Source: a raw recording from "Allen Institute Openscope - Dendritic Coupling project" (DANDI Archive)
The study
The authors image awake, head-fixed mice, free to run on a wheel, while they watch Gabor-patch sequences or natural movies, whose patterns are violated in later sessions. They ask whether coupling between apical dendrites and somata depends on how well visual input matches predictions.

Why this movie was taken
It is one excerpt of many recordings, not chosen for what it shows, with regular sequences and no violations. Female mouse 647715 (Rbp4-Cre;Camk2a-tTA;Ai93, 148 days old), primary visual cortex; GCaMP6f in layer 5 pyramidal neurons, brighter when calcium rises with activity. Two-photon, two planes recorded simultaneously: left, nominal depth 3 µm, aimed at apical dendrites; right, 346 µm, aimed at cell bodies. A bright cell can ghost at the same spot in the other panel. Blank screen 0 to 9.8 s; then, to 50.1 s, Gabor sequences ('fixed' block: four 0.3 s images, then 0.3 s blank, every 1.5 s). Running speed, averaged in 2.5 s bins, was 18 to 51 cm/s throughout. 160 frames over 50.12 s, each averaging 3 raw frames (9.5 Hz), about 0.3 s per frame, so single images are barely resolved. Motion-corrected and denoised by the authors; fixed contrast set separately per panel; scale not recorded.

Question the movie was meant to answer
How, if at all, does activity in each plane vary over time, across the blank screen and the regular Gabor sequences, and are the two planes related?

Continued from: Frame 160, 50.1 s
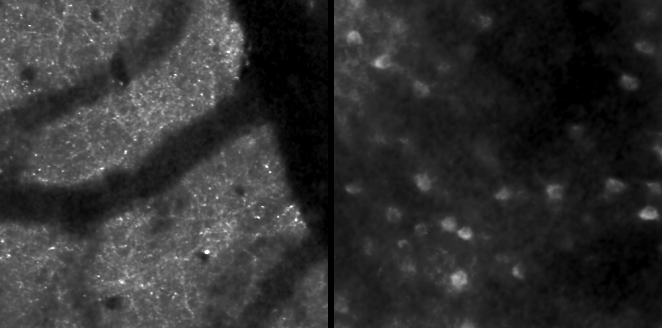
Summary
Layer 5 pyramidal neurons raise calcium in two compartments: the soma, when it fires, and the apical tuft, through back-propagating spikes or local regenerative events. Their activity here is sparse and passes from cell to cell. During the blank screen, single somata (3.5, 7.3 and 9.5 s) and a broad set of layer 1 branches (5.7 to 6.3 s) were already active in the running mouse. Several somata brightened at 10.1 s, just after Gabor onset, but this group response did not reliably recur. Later bursts were mostly staggered, with group events at 13.6 to 14.2 s and 16.4 to 16.7 s and a relative lull from about 24.9 to 27.1 s.

Layer 1 branches filled abruptly and usually faded within about a second, at 5.7, 14.2, 16.7, 20.5, 22.4, 35.0 and 38.8 s. Most accompanied somatic rises; the 20.5 s event had no clear partner. Conversely, strong bursts at 28.4, 33.7 and 38.1 s lit no sampled branch.

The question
The movie answers this partly. Activity varies clearly in both planes: scattered somata rise and fall over about one to several seconds, while layer 1 shows brief branch events above a steady mesh. Both are active before the Gabors. Summed somatic rises are then about twice as frequent and large as in the blank, whereas layer 1 activity changes little. Running slowed from 38 to 18 cm/s at the same moment, so the Gabors are not shown to be the cause.

The planes are related, but weakly overall: their rises coincide more often than in time-shifted comparisons (r = 0.24, p about 0.007). A few pairings recur, while many somatic bursts have no layer 1 partner. In other work, nearly all layer 5 tuft events appear in the soma, but about 40% of somatic events fade before the tuft (PMC6974354). No branch can be traced to a soma here, so coupling within single neurons is untested, and without violations, so is its dependence on prediction.

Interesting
The tapered edge soma burst at 10.4, 18.9, 29.3, 40.0 and 46.0 s, and each time short segments from the same middle-island set lit within about 0.3 s. They lie far from its position, so they are not ghosts. This may be one neuron's soma and tuft, or two cells sharing input. The repetition is fairly sure, the link is not; tracing the trunk through depth would settle it. The soma beside the touching pair similarly shared branches at 22.4 and 38.8 s, but not at 32.5 s.

Separate layer 1 segments fill together across vessels (5.7, 14.2, 16.4, 22.4, 38.8 s), suggesting one tuft's regenerative spike or shared input. The coincidence is fairly sure, the cause is not. Sparse labelling and faster volumetric imaging could separate these.

Some somata may prefer a sequence phase. The cell that jumped at 18.0 s started all six of its Gabor-period bursts about 0.5 to 0.75 s into a sequence, and the star-shaped cell its seven at about 0.6 to 1.1 s. The touching pair is less consistent: the compact cell began near 0.3 to 0.8 s, its partner usually near 1.0 to 1.2 s but also at 16.1 and 47.3 s. Confidence is low to moderate, because most sequences are skipped and several cells were compared. The population as a whole shows no reliable phase. Averaging many trials and shuffling Gabor order would test this.

